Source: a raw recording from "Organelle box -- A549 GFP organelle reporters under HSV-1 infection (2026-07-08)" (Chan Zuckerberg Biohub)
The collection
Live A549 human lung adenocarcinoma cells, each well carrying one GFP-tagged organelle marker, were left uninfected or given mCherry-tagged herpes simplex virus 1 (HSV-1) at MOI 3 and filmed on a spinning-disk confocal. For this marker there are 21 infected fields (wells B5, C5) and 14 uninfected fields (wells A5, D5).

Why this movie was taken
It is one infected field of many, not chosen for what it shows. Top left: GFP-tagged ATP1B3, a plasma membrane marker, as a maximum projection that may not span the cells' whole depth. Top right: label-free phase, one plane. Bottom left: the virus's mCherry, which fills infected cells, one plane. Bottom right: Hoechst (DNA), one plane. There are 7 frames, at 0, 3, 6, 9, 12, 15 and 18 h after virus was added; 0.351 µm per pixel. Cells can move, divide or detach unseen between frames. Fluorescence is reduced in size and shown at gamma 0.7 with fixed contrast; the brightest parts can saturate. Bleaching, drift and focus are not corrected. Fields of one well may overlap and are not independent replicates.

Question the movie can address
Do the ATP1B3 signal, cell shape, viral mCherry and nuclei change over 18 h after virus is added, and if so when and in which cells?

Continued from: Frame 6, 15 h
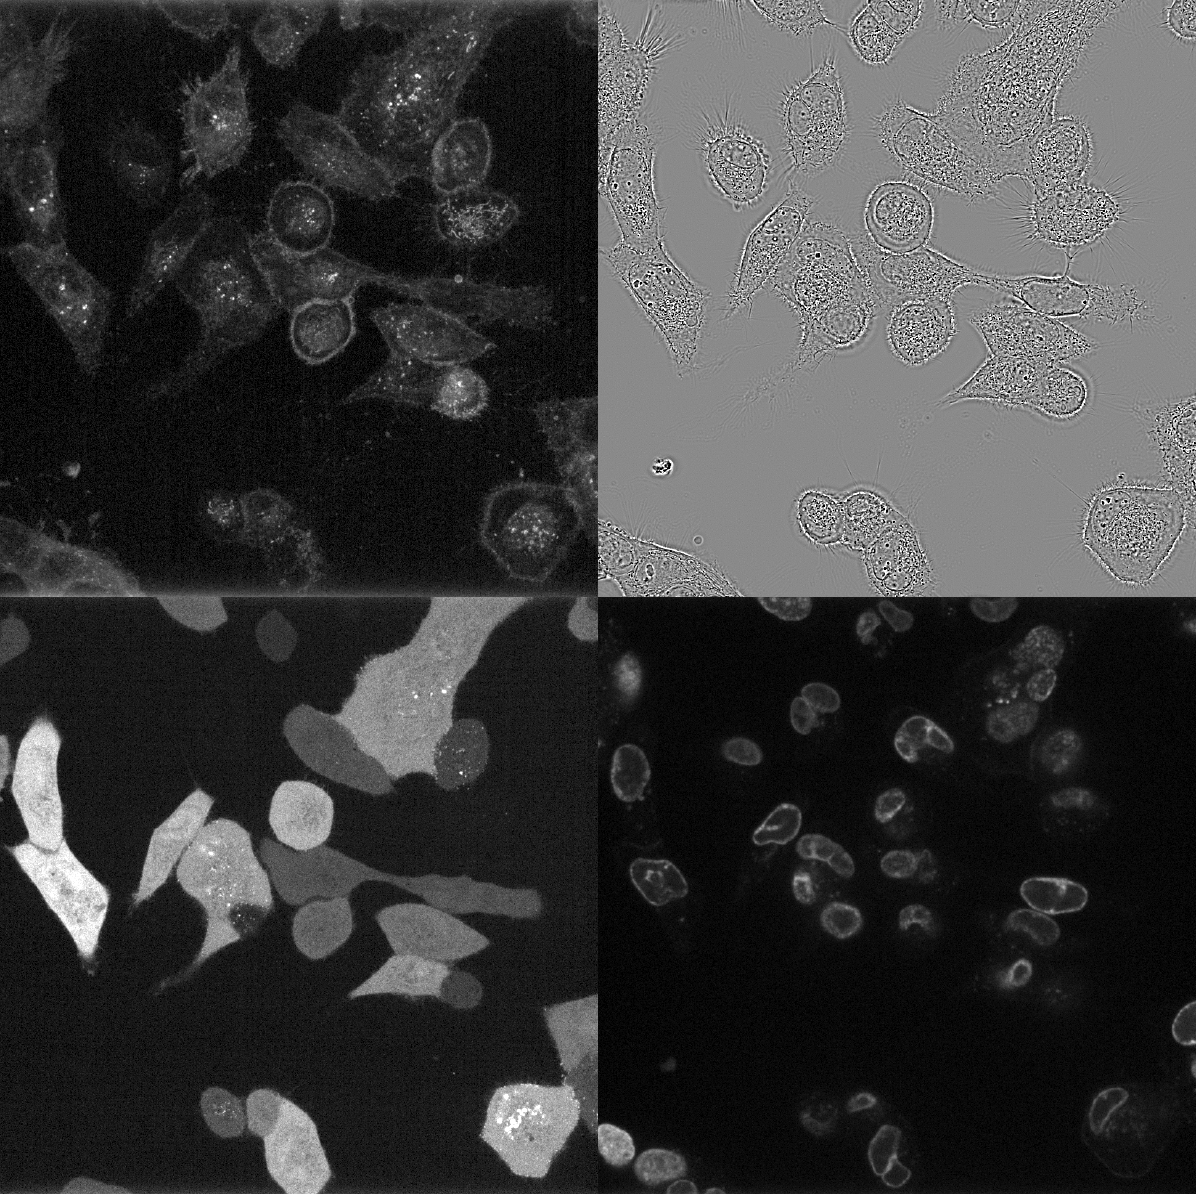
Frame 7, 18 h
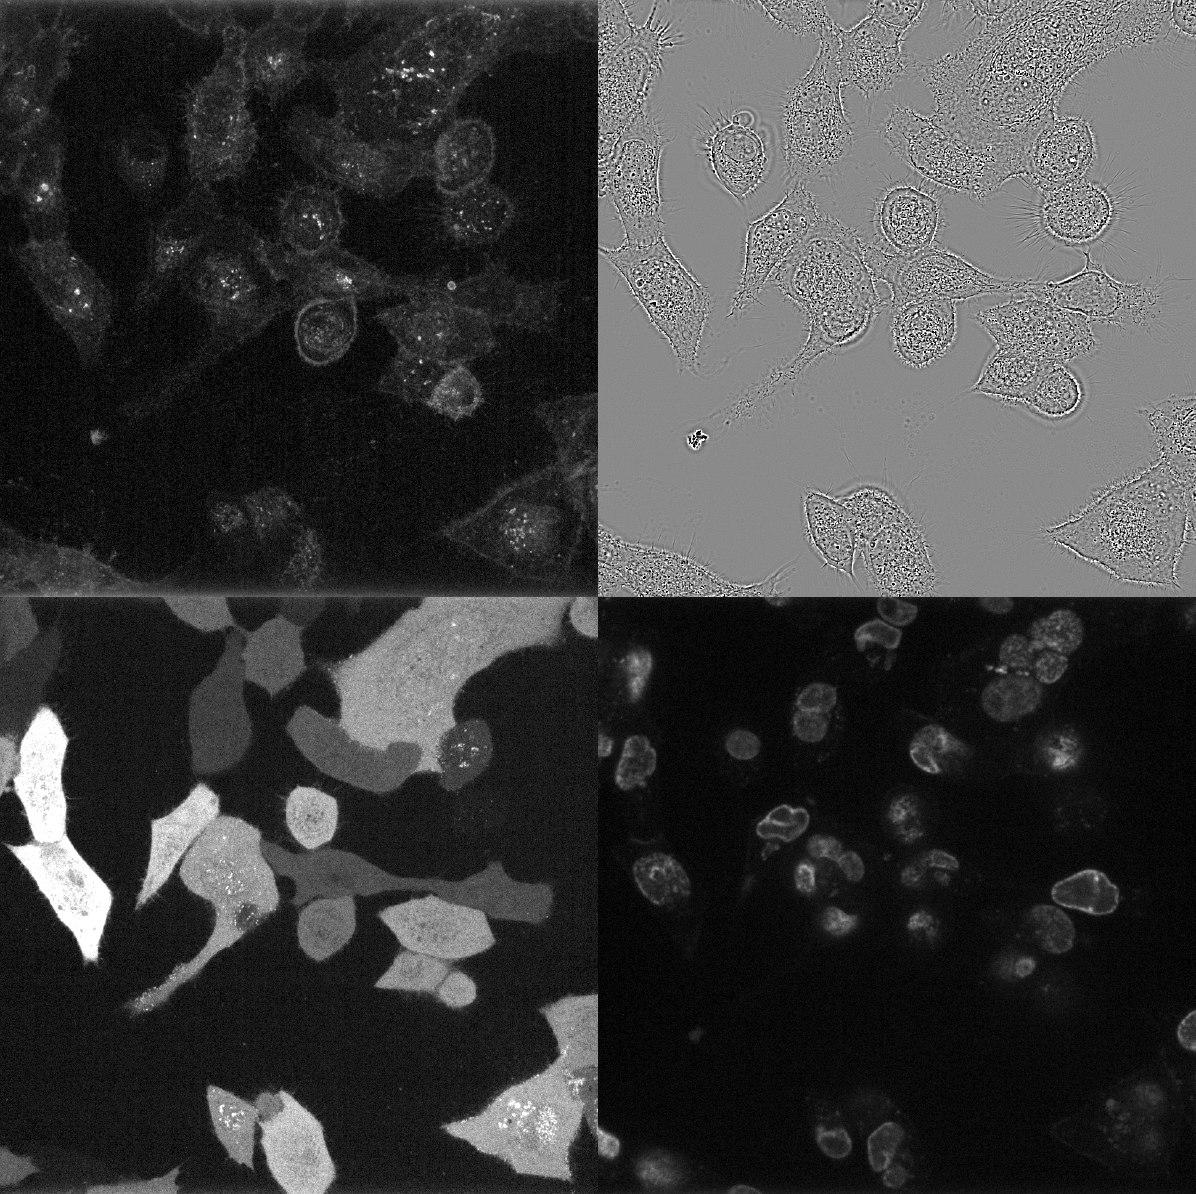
HSV-1 expression is reaching late starters while most early ones slow. The left-edge cells reach the top of the display range, so their true level is hidden. The tapered and upper cells gain only about a tenth, a first sign of a plateau, but the spindle cell still gains nearly a third. The leftmost cell of the bottom cluster and the round, late-starting cell under the bridging group catch up with their neighbours. The spiky upper-left cell, negative until now, elongates and becomes weakly positive, and faint mCherry appears in the lower-left cell and the right-hand round cell.

The upper cell's continuous mCherry and ATP1B3 outline now encloses four clustered nuclei, so it is probably several cells fused or tightly overlapping.

Rounding is not a one-way path to death here: the lower-right cell re-spreads into a broad triangle despite strong mCherry, and its mCherry clumps break into many puncta. Conversely, an upper-left cell stays rounded and now blebs without detectable mCherry, perhaps from stress, dying or abortive infection.

ATP1B3 gathers into bright interior clumps in the round cell above the bridging cell while its rim fades, suggesting internalisation, though the former polygonal cell below keeps a clear if dimmer rim. Mean ATP1B3 over covered area is now about a third of its 0 h value, against more than four fifths in two uninfected fields, so bleaching alone does not explain the loss. The right-hand cell's ribbons become puncta. DNA rims persist in some infected nuclei, while others look patchy, partly from focus.

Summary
A549 cells keep the β3 subunit of the Na⁺/K⁺-ATPase (ATP1B3) at the plasma membrane, while HSV-1, from other work, expresses genes in a nuclear cascade that redirects host synthesis, chromatin, cytoskeleton and membrane traffic. At 0 h the cells formed a flat, incomplete sheet without detectable mCherry. Some retracted onto ATP1B3-positive fibres by 3 h, and by 6 h many had rounded while only two showed faint reporter. At 9 h mCherry was plain in several cells, some nuclei had DNA rims around darker interiors, probably where viral replication compartments displaced host chromatin (as described in PMC6832731), and ATP1B3 formed a ribbon network in the tapered cell, which became scattered puncta by 12 h. From 12 to 18 h more cells became positive; the left-edge cells rose to the display limit, while the tapered and upper cells slowed only after 15 h. ATP1B3 fell to about a third of its starting level and stood out as interior clumps in several cells. Some strongly positive cells re-spread by 18 h, so rounding was not simply terminal.

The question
Largely yes: all four readouts change. Cell shape changes first (clearly by 6 h), before clear mCherry; mCherry is unmistakable at 9 h and rises unevenly through 18 h. DNA rims are clear from 9 h, mostly in positive cells. ATP1B3 shifts from broad surface signal toward dimmer signal with interior clumps at 15–18 h, although some cells keep clear rims. Two uninfected fields filled their gaps, stayed flat, kept dividing and showed no mCherry; their ATP1B3 fell by only 16–18%, against about 69% here, and two other infected fields matched this one. Breakup of the sheet and most ATP1B3 loss therefore accompany infection, though reduced synthesis, removal from the surface and changed geometry are not separated. Hoechst dimming is much less specific: uninfected nuclei lost 37–46%, infected ones 58%. Shape tracks reporter poorly, partly because some cells rounded while negative and turned positive later; at least one stayed negative to 18 h. The 3 h intervals leave some identities uncertain.

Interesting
1. Late starters overtake early ones: the left-edge cells, at most a trace at 9 h, outshine the spindle, tapered and upper cells by 15 h. In other work onset times vary by more than 3 h and onset is correlated with, but does not always indicate, expression level (PMC5671993). Host state, genome number or cell thickness could contribute. Confidence is high for the pattern, low for the cause. Test by single-cell tracking with viral genome counts and volume-corrected mCherry.

2. Nuclear reorganisation does not scale with reporter: the long bridging cell has DNA rims at 9 h while its mCherry is about a sixth of the tapered cell's. Replication may run ahead of reporter accumulation. Confidence is moderate, since Hoechst is one plane. Test with ICP8 staining, nuclear z-stacks and a viral polymerase inhibitor.

3. ATP1B3 ribbon networks appear transiently, in the positive tapered cell at 9 h and at 15 h in a rounded cell whose mCherry is only just detectable by 18 h. Similar networks occur in another infected field but were not seen in the two uninfected ones, so infection is a likelier trigger than shape change alone. They could be Golgi, tubular endosomes or folded surface membrane. Confidence is moderate that they accompany infection, low on identity. Test with Golgi, endosome and surface-only labels, imaged every few minutes beside uninfected cells.

